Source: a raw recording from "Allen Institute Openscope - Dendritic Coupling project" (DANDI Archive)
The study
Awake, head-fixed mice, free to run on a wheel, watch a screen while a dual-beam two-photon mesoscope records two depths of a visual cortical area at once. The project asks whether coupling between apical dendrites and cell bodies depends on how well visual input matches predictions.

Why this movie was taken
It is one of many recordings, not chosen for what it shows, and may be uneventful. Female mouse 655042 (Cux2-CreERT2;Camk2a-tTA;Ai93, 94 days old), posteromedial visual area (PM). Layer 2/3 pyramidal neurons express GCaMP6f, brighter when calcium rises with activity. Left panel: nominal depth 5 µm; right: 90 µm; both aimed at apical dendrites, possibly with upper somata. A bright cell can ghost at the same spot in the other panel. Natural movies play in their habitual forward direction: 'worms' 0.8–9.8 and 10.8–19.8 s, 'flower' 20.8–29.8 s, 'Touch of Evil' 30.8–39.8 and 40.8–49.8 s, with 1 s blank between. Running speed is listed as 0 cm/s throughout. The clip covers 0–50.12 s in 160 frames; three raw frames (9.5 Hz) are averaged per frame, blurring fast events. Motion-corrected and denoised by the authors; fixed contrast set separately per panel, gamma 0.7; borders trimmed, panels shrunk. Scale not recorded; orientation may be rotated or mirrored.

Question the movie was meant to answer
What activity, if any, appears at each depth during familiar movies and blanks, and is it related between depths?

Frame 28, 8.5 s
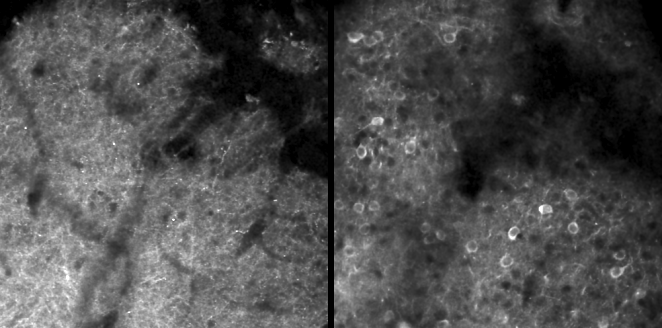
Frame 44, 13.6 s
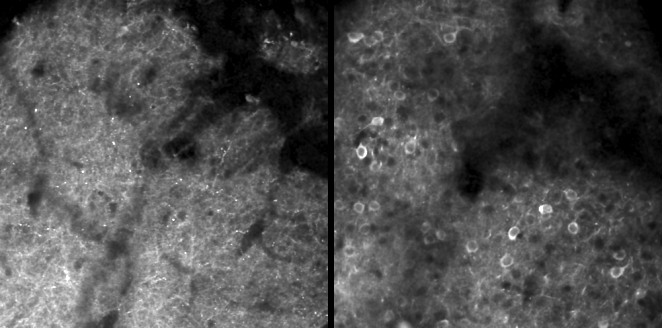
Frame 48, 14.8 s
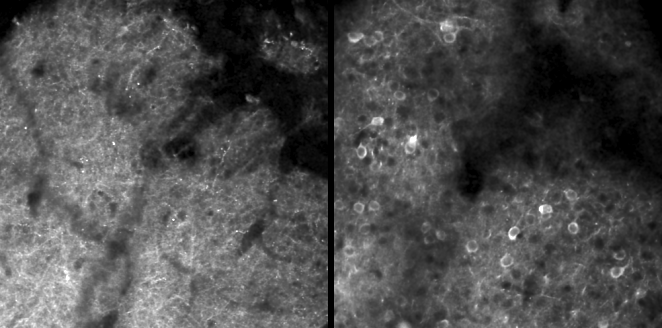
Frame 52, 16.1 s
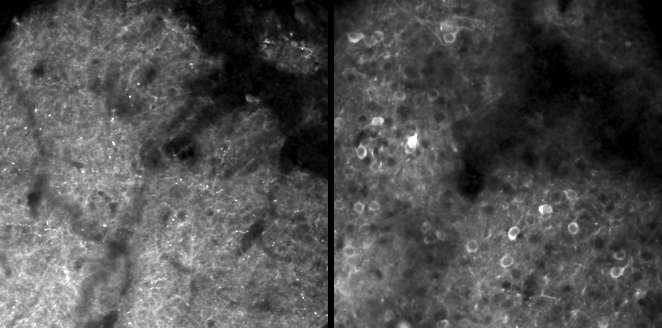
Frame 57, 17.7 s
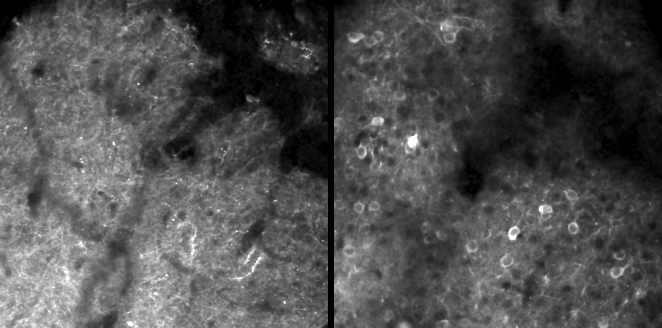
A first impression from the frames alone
Different structures fire 5.8-6.0 s into three different movies. Seen (notes and sheets): the vessel-side branches with their deeper body light at 6.6, 16.7, 26.5-26.8 and 46.6 s, in four of five cycles across 'worms', 'flower' and 'Touch of Evil'. The elongated body lights at 26.8, 36.6 and 46.6 s. Two separate structures share one phase across unrelated movies. Established: mouse visual neurons can fire at fixed moments of a repeated movie, but that would normally differ between movies. Inference: the cells may follow elapsed time since onset, a learned session rhythm, a common luminance or cut structure, or a slow arousal cycle near 10 s. The elongated body also fired off phase at 24.3-24.6 s.

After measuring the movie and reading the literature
Cells fire 5.9 s into three movies
In one 50-second recording, a nerve cell with its upper branches flashed about 5.9 seconds into four of five film clips, and a second cell did so in three of five, although three different films were shown.

The deciding tests could not be run: the stimuli, eye and face traces and full session are not in these files. A further limit is that two of three other movie recordings do not show the effect.

What is seen is still clear. In PM, a faint deep body and a set of shallow branches rise together (r=0.87), probably one cell (inference). They brighten only four times in 50 s, 5.8-6.0 s into 4 of 5 presentations: both 'worms', 'flower', and the second 'Touch of Evil'. A separate elongated body does so in 3 of 5, 'flower' and both 'Touch of Evil', with three off-phase peaks as well. Given their event counts, the first alignment has p=0.0002 and the second only 0.024. The reader's observation holds, though the second structure alone is weak evidence.

The wider pattern carries more weight. With onset and blank periods removed, 8 of the 12 units active in at least two different movies reuse a phase across movies (null 2.6, p=0.004); without the two named structures, 6 of 10 (p=0.003); with stricter merging of regions, 4 of 6 (p=0.018). Cells use different moments, near 3.8, 5.9 and 7.5 s. One other PM recording repeats this (6 of 9, p=0.001). Another PM recording does not (2 of 22), nor does LM in this mouse while running (0 of 2, low power), although both repeat strongly for the same movie. A Gabor recording folded at 10 s is negative.

The raw data were denoised by their authors, averaged over three frames and cut to 50 s. Denoising and averaging can blur events by a fraction of a second, but cannot plausibly place separate events 10 s apart. The excerpt matters more: five presentations could flatter a chance pattern. Motion is under 0.1 pixel and no ghost explains the events.

The cause is untested. A spontaneous 10 s cycle is unlikely, because timing follows 10.01 s and the field as a whole does not. Shared visual features, onset-locked eye or face movements, and chance alignment of multi-field neurons all remain possible. I give an onset-locked neural response partly independent of content about 38%, and the clock reading 30%.

No source paper was found and the record reports no result. The nearest paper opened, PMC13496207, reports stimulus-reset trajectories carrying elapsed time in the same area, over at most 2.5 s, without addressing stimulus identity. Left as new, within the open papers searched, is single cells sharing a late moment across different movies.

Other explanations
1) Shared visual features at matching times in the clips (about 22%). Not testable: the stimuli are not available. Against: several phases would each need one, and Touch of Evil versus flower share nothing in rec_15985571 despite strong same-movie responses; other retinotopy and mouse, so not excluded. PMC8397750 calls its 30 s Touch of Evil clip continuous with no cuts; that this clip comes from it is inference.
2) Movie-specific responses coinciding by chance (about 20%). For: PM neurons have several movie-fields (PMC10619982); structure 2 alone is weak (p=0.024); two of three other recordings negative. Against: population tests p=0.003-0.018 without the named structures, and a second positive recording.
3) Onset-locked eye, face or pupil changes (about 17%). Not testable: no such traces. Only running (0 throughout) is excluded.
4) Spontaneous arousal cycle near 10 s (about 2%): frame-precise period of 10.01 s, global traces out of phase, Gabor control negative.
5) Optics, motion, processing (about 1%): checks.

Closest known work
Nearest: PMC13496207 (opened at passages): two-photon L2/3 in medial visual cortex (PM) and PPC of passive mice; stimulus onset starts trajectories that carry elapsed time. Same: area, layer, passive viewing, onset-locked time. Differs: 0.2 s audiovisual stimuli, intervals 0.5-2.5 s, ramps; stimulus identity not addressed. Left as new: brief late transients (about 3.8-7.5 s) reused by single cells across different ongoing movies.
PMC10619982 (opened, passages): AM-PM cells have several repeatable movie-fields; no comparison across unrelated movies in the passages read.
PMC8397750 (opened): precise sparse V1 episodes with variable gain for one movie; fits skipped trials.
PMC7973048 (opened, passages): delayed transient V1 peaks after flashes without reward, but neutral pairing gave no interval timing.
PMC6974354 (abstract only): strong soma-tuft coupling in L5; the paired body and branches here are unsurprising.

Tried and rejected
Motion and focus, crosstalk twins: rejected. Field-wide arousal: only 16.7 s coincides. Wrong labels: unlikely. Trivial onset or blank responses and double-counted ROIs: tested in a check by cutting to 1.5-9 s and stricter merging; effect remains but counts fall from 10 hits to 8, then 5. A check's ten hits included two pairs of related ROIs or weak single pairs, so a check supersedes it. Random ROIs: 6 of 1500 exceed the phase statistic, on or near active cells and branches. Wrong period: 8-9.5 s destroys alignment for structure 1; structure 2 keeps partial values at 9.5 and 10.5 s (5.4, 9.7 against 12.0). A check crashed on rec_15984754 and was rerun at lower threshold.

